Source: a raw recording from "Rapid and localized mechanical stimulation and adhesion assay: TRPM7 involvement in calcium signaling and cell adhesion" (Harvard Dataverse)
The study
The authors vibrate a soft gel beside single human umbilical vein endothelial cells (HUVECs) with a glass probe and record intracellular calcium. One series varies the gel coating; another compares TRPM7 siRNA with non-targeting siRNA.

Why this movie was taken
It is one of many single-field recordings, collected to compare conditions, and was not chosen for what it shows. This one is from the coating series: full fibronectin with crosslinker (the control), no siRNA, 20 kPa polyacrylamide, 37 C. Left: DIC. Right: the same field as the YPet/ECFP ratio of the Cameleon calcium sensor (higher = more calcium), log colour scale: blue <=1.5, cyan 2.0, green 2.7, yellow 3.7, red >=5. Brightness follows sensor fluorescence; colour in dim areas is unreliable. 40x widefield, about 0.4 µm per pixel (inferred). There are 16 unevenly spaced frames: 0, 30, 60, 90, 120, 234, 240 s, then every 10 s to 320 s, and 350 s. The stimulus falls in the unfilmed gap between frames 5 and 6 (120-234 s): a probe set on the gel about 6 µm from the cell edge, briefly vibrated (about 207 Hz) and lifted. Probe position is not logged. Smoothed and background-subtracted per frame; no bleach or drift correction.

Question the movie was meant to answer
Does the calcium ratio in the cell differ before and after the vibration, and if so where and for how long?

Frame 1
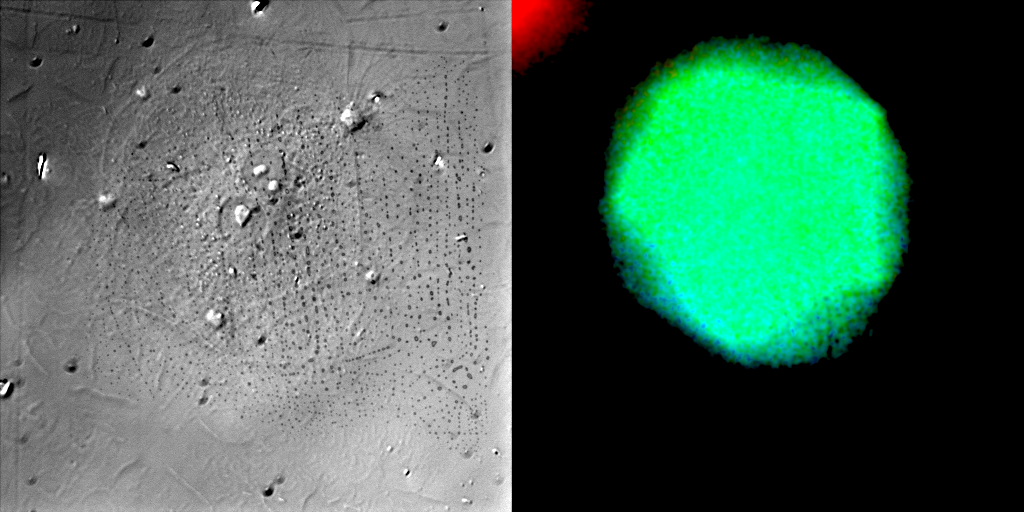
This is a single endothelial cell, of the type that lines blood vessels, spread on a soft fibronectin-coated gel. In such cells, integrins grip the fibronectin and link it to actin, so gel movement can pull on the cytoskeleton and membrane. Pumps normally keep cytosolic calcium near 100 nM by exporting it or loading it into the endoplasmic reticulum. Stretch can let it back in through mechanosensitive channels, with TRPM7 the study's candidate, and store release through IP3 receptors can amplify that entry. Cameleon reports the result: calcium-bound calmodulin folds the sensor, raising FRET and the YPet/ECFP ratio. The later vibration of the gel beside the cell asks whether force carried through the matrix is enough to open this pathway.

For now the cell appears to be at rest. It is broadly spread, with granular cytoplasm around what look like two nuclei with prominent nucleoli, so it may be binucleate. The ratio is nearly uniform, with a median of about 2.3 and no local hotspot or wave. The thin margin holds too little sensor for its slightly lower values to be trusted. A bright object at the field's edge reads 5 or more. It is probably a neighbouring cell, although DIC shows no clear outline there, and its ratio could mean high calcium, an unbalanced sensor or other fluorescent material.

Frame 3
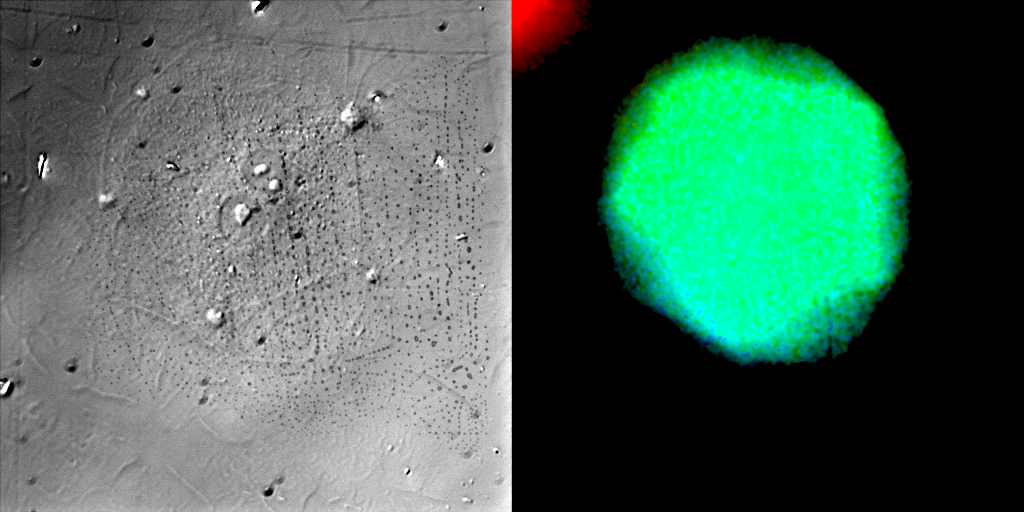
The cell holds its resting calcium steady, with leak into the cytosol presumably balanced by pumps returning calcium to the endoplasmic reticulum or out of the cell. Over these first three baseline frames (about a minute by the recording schedule), the median Cameleon ratio of the cell body stays at about 2.3. One margin reads about 5% lower in all three frames and the opposite side slightly higher. This steady offset more likely reflects thin cytoplasm and imperfect background subtraction than a standing calcium gradient, which diffusion and pumps would tend to flatten. The nuclei and outline keep their places to within about 1 µm, while small granules shift between frames, as expected of a live cell with moving organelles. It shows no clear sign of retracting or contracting.

Endothelial cells can fire spontaneous calcium spikes, but none appears here, although a brief one could fall between frames 30 s apart. The bright object at the field's edge still reads 5 or more, which argues against a short transient and leaves sustained high calcium or an abnormal signal. Because the scale saturates there, changes above 5 would be hidden.

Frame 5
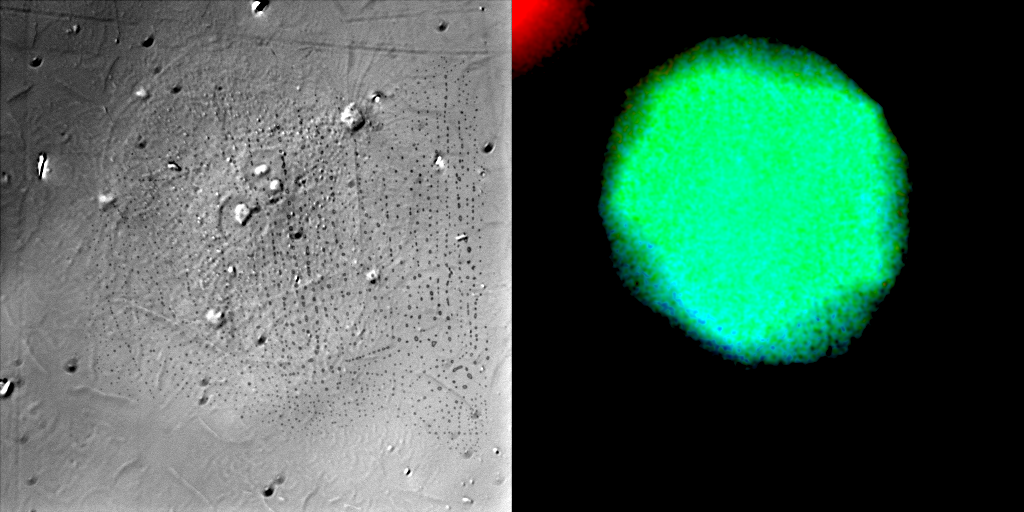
The cell is still at rest, with no visible calcium event. This is the fifth and last baseline frame (120 s by the recording schedule), and the median Cameleon ratio of the cell body remains at about 2.3. Leak and pumping are therefore probably still balanced, and repeated imaging has not visibly provoked calcium entry or store release. The nuclei, larger surface particles and cell outline stay within about 1 µm of their starting places, so adhesion looks stable going into the vibration, while small granules go on shifting within the cytoplasm.

The slightly lower ratio along one margin recurs at about 2.2. After the stimulus, that side should be compared with its own baseline.

The bright object at the field's edge remains at 5 or more, still unexplained. A spike shorter than the 30 s sampling interval could have been missed in the cell.

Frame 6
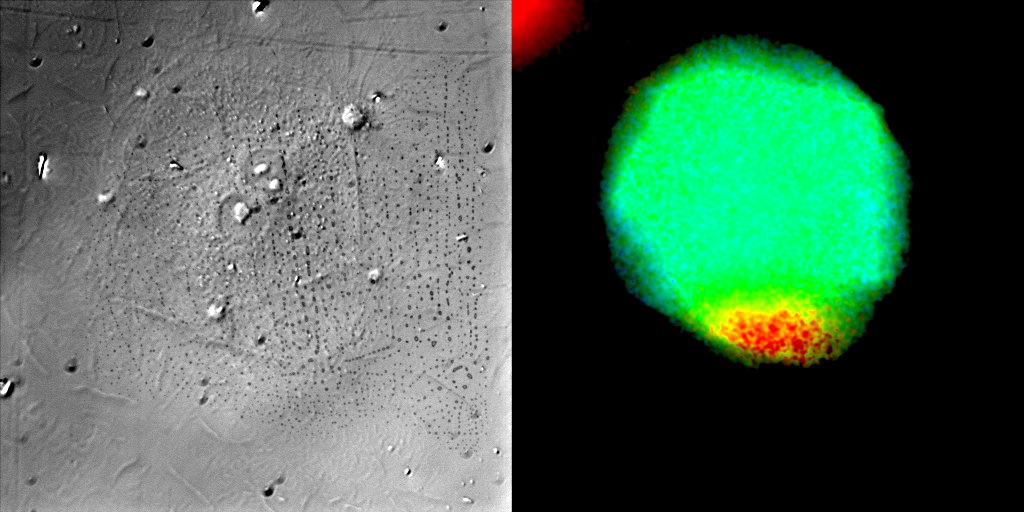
The cell now has a strong but local calcium rise at one margin, and the cytoplasm there has been pulled inward. The probe's position was not logged, but this is most likely the side it stood on. In this first frame after the vibration (234 s by the recording schedule), the Cameleon ratio averages about 4.5 in a patch at the edge that read about 2.2 before, with scattered points at 5. The rise falls to half about 23 µm in and fades out by roughly 45 µm, leaving the nuclear region and far side at about 2.3. A bright particle on the cell and a thin straight line, perhaps a stress fibre or fold, lie about 1-2 µm closer to the nuclei than at 120 s. Gel marks just outside the cell have barely moved, so this is a local shift of the cell and not drift.

This pattern fits calcium entering at the stressed edge, probably through stretch-activated channels, while buffers and pumps limit its inward spread. In HUVECs vibrated with a similar probe, EGTA abolished most responses, and blocking stores or phospholipase C left mainly local ones [PMC3203865], so weak store amplification could explain the confinement. The inward shift could be recoil after some adhesions let go, or contraction; a small membrane tear remains possible. Onset fell in the unfilmed gap, so this could be an early wave, a sustained local signal or a shrinking remnant. The bright object at the field's edge still reads 5 or more.

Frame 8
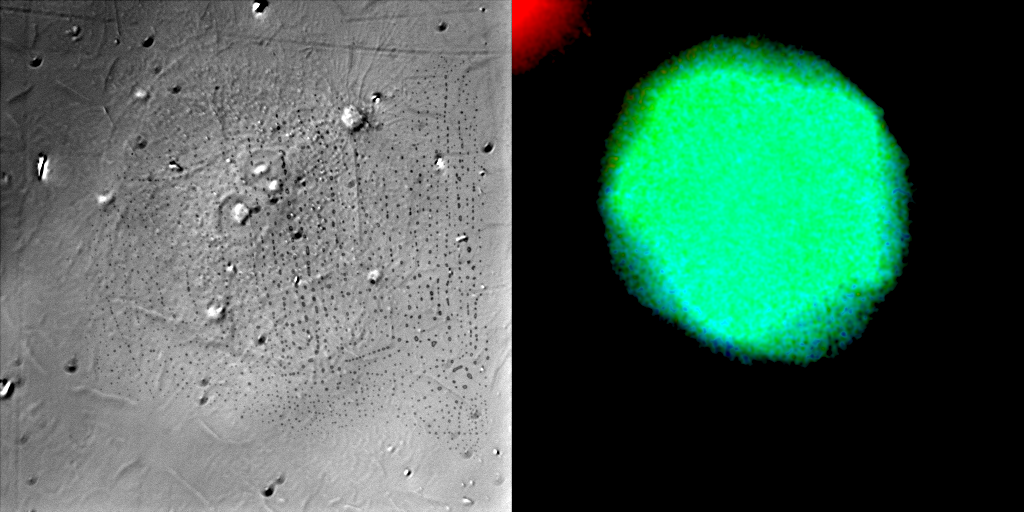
The cell clears its local calcium rise within about 16 s, so the response at the stressed edge is a brief transient. By the recording schedule, the patch falls from a Cameleon ratio of about 4.5 at 234 s to about 2.75 at 240 s and 2.25 at 250 s. Only a faint excess of 0.1-0.2 remains in the outermost 10 µm or so, over a baseline of about 2.2. The excess shrinks with a time constant of about 4-5 s and draws back toward the margin, while the nuclear region stays at about 2.3. This argues against the early-wave and sustained-signal readings left open earlier.

Calcium entry or release must have largely stopped, probably because the channels closed once the vibration ended. Plasma-membrane and endoplasmic-reticulum pumps then probably outpaced what remained, while diffusion diluted some into the large cell body below detection. The lack of spread suggests that IP3-receptor amplification, if present, stayed local. The displaced cytoplasm does not spring back as calcium falls, so the inward shift outlasts the signal. The sensor-filled edge draws in by a further 1 µm or so, partly because the sensor dims as calcium falls. A small, quickly resealed tear remains possible. Peak height and full duration are unknown because onset was unfilmed. The bright object at the field's edge stays at 5 or more.

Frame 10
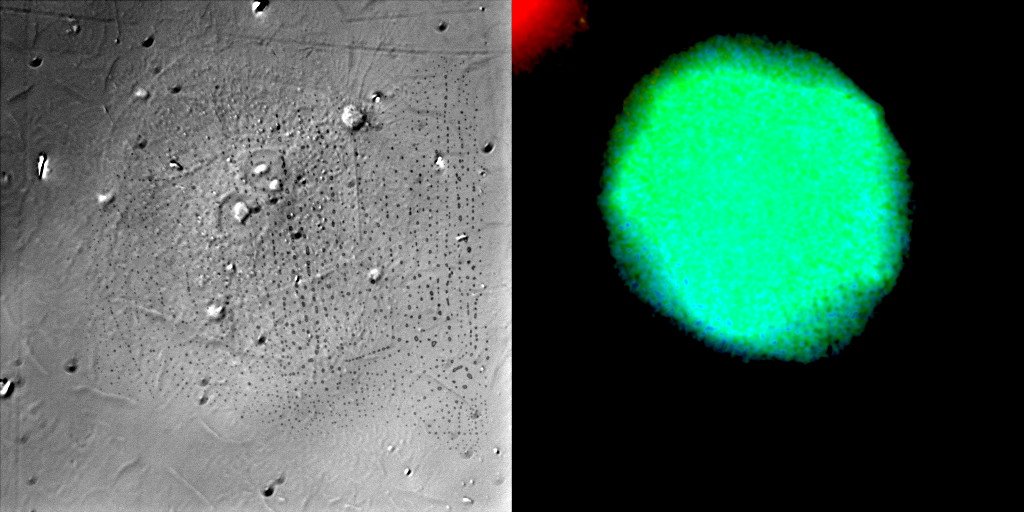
The cell returns fully to its resting calcium level after the transient, with no second rise. In the two frames since 250 s (260 and 270 s by the recording schedule), the Cameleon ratio of the cell body holds at about 2.3. The stimulated margin reads about 2.2, its own pre-vibration level, so the faint excess left at 250 s has gone.

Endothelial cells responding to agonists often show repeated spikes, or a plateau maintained by store-operated entry. Neither is visible here over about 20 s, so the stimulus probably did not drain the endoplasmic reticulum enough to trigger sustained refilling, although weak or very local entry could go undetected. The steady baseline also argues against a lasting membrane leak, but not against a tear that had already resealed. The cytoplasm at the stimulated margin stays about 2 µm inward of its starting place without moving further in DIC, so the shift is not a continuing contraction. The nuclei hold their places to within about 1 µm. The bright object at the field's edge remains at 5 or more, still unexplained.

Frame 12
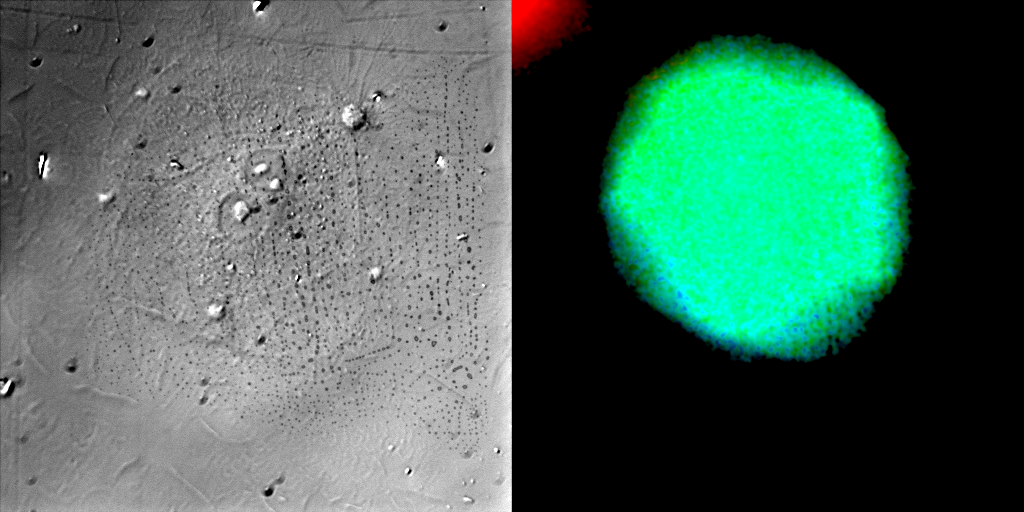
The cell remains at its resting calcium level, with no visible second response. In the two new frames (280 and 290 s by the recording schedule), the Cameleon ratio of the cell body stays at about 2.3. The stimulated margin stays near 2.2, with scattered lower specks no larger than the flicker in thin, weakly labelled cytoplasm, so they do not show calcium falling below baseline.

Quiet has now lasted about 40 s since the transient faded. This strengthens the case for a single, self-limited response: the entry route has probably stayed shut once the force was removed, and leak and pumping are balanced again. Slow oscillations with periods of a minute or more are still possible. The margin keeps the inward position it took up around the stimulus, and the nuclei hold theirs, so the calcium rise has not been followed by progressive contraction or by visible re-spreading. The bright object at the field's edge still reads 5 or more.

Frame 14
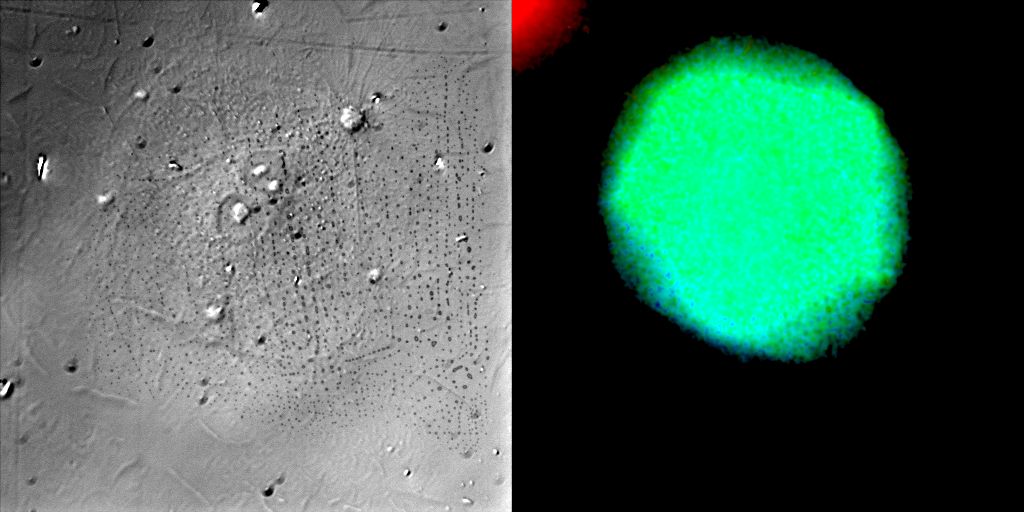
The cell stays at rest, with its calcium balance holding for about a minute since the local transient cleared. In the two new frames (300 and 310 s by the recording schedule), the Cameleon ratio remains at about 2.3 across the cell body. The stimulated margin stays near its own pre-vibration level of 2.2. Frame-to-frame differences are about 1% and have no focus or advancing front, so there is no new wave.

The longer quiet period makes delayed store release or a slowly developing entry phase less likely, and fits pumps again matching a small resting leak. It cannot show whether TRPM7, another channel or a resealed tear let the calcium in. The nuclei hold their places to within about 1 µm, and the stimulated margin has neither recovered its original position nor clearly retracted further. That fits adhesions or cytoskeleton that were reset once by the force. The bright object at the field's edge still reads 5 or more.

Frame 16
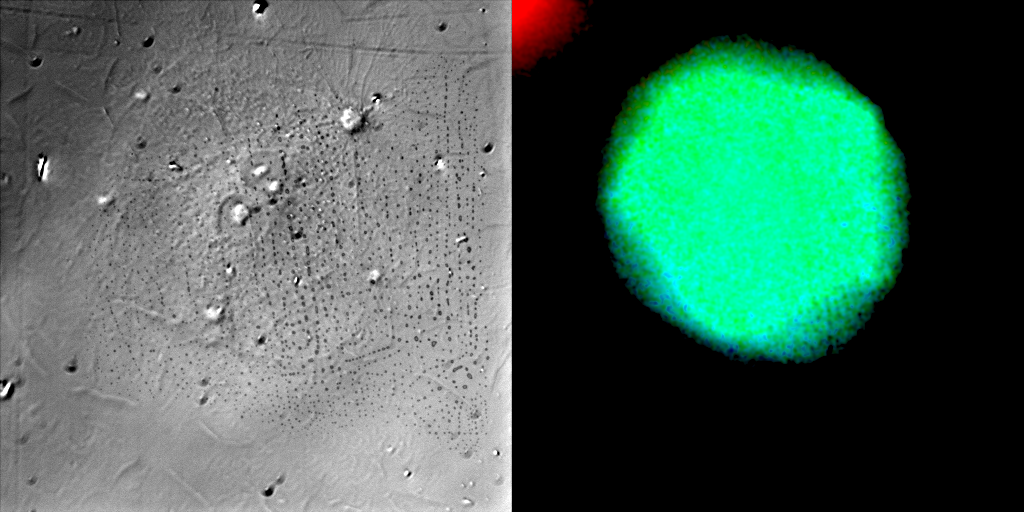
The cell ends the recording at rest, having kept its calcium near baseline for about 100 s after the local transient faded. In the last two frames (320 and 350 s by the recording schedule), the Cameleon ratio stays at about 2.3. The stimulated margin reads very slightly higher in the final frame, but the shift is no larger than earlier frame-to-frame variation and has no focus or front, so it is not a second response. A brief spike in the last 30 s gap could be missed.

Overall, calcium differed from baseline only at one margin; it was nearly back by 250 s and fully back by 260 s. Force through the gel probably opened a short-lived local entry route, and pumps and diffusion then removed the load. The same margin was shifted about 2 µm inward, and once slight stage drift is allowed for, it has not recovered by 350 s. The cell therefore carries a lasting local mechanical change, although nothing indicates that it is dying or leaking calcium. This single cell cannot identify TRPM7 as the channel, or exclude a resealed tear. The bright object at the field's edge stays at 5 or more, unexplained.

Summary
An endothelial cell grips fibronectin through integrins, so gel movement can load its cytoskeleton and membrane. In similar cells this opens calcium channels, stores can amplify the entry, and pumps restore the resting level. Here the cell rested from 0 to 120 s, with a nearly uniform Cameleon ratio of about 2.3. In the first frame after vibration (234 s), one margin, probably the side nearest the unlogged probe, averaged about 4.5 over its own baseline of 2.2, and the signal fell smoothly toward an unchanged nuclear region. The margin dropped to about 2.75 at 240 s and 2.25 at 250 s, regained baseline by 260 s, then stayed quiet through 350 s. Between 120 and 234 s the cytoplasm at the same margin also shifted about 2 µm inward, and it did not recover. Brief local entry followed by pumping, buffering and diffusion explains the calcium best. A quickly resealed membrane tear could look the same, and the movie cannot separate TRPM7 from other channels or local store release.

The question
Yes: calcium differed after the vibration, but only at one margin and briefly. The movie answers this partly. The five frames from 0 to 120 s give a stable baseline. The 234 s frame shows the marginal rise, 240 s its decline, 250 s a faint remnant at the outer edge and 260 s the baseline. Frames to 350 s show no second response. "Where" is fairly clear: the rise reached half its height about 23 µm from the edge and faded by about 45 µm. Probe position is unknown, but five other recordings from the dataset all responded first on this same side of the field. A wider rise could have come and gone before 234 s. "How long" is open: the signal was visible for 16 to 26 s after 234 s, decaying with a time constant of about 4-5 s, but onset and peak were unfilmed. One cell without an unstimulated control cannot prove cause.

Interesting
1. The rise was absent from the nuclear region in every filmed frame. Other recordings show both local and whole-cell responses. In earlier HUVEC work with a similar probe, 80% of control responses were global and 20% local, and blocking stores or phospholipase C made most local [PMC3203865]. Weak IP3-receptor amplification, or strong local buffering and pumping, could therefore confine it. Confidence is high in the confinement as filmed, low in the mechanism. Image continuously through the stimulus, with calcium-free medium, IP3-receptor block or SERCA inhibition, and add a membrane-impermeant dye to detect a tear.

2. The cytoplasm at the calcium-responding margin moved about 2 µm toward the nuclei across the stimulus, while gel marks just outside barely moved, and it stayed there. It could be recoil after adhesions released, actomyosin contraction, or direct displacement by the vibrating gel. In smooth muscle cells a single transient stretch lowers traction and F-actin within seconds [PMC2917357], so contraction need not be involved. Confidence is high in the shift, low in its cause. Film the vibration with labelled paxillin and traction beads, with and without myosin inhibition.

3. The bright object at the field's edge read 5 or more in every frame. It could be a neighbour with sustained calcium overload or an unbalanced sensor, or other fluorescent material, since DIC shows no clear cell there. Confidence is high in the reading, low in its meaning. Calibrate it with ionomycin and EGTA, and stain for viability.

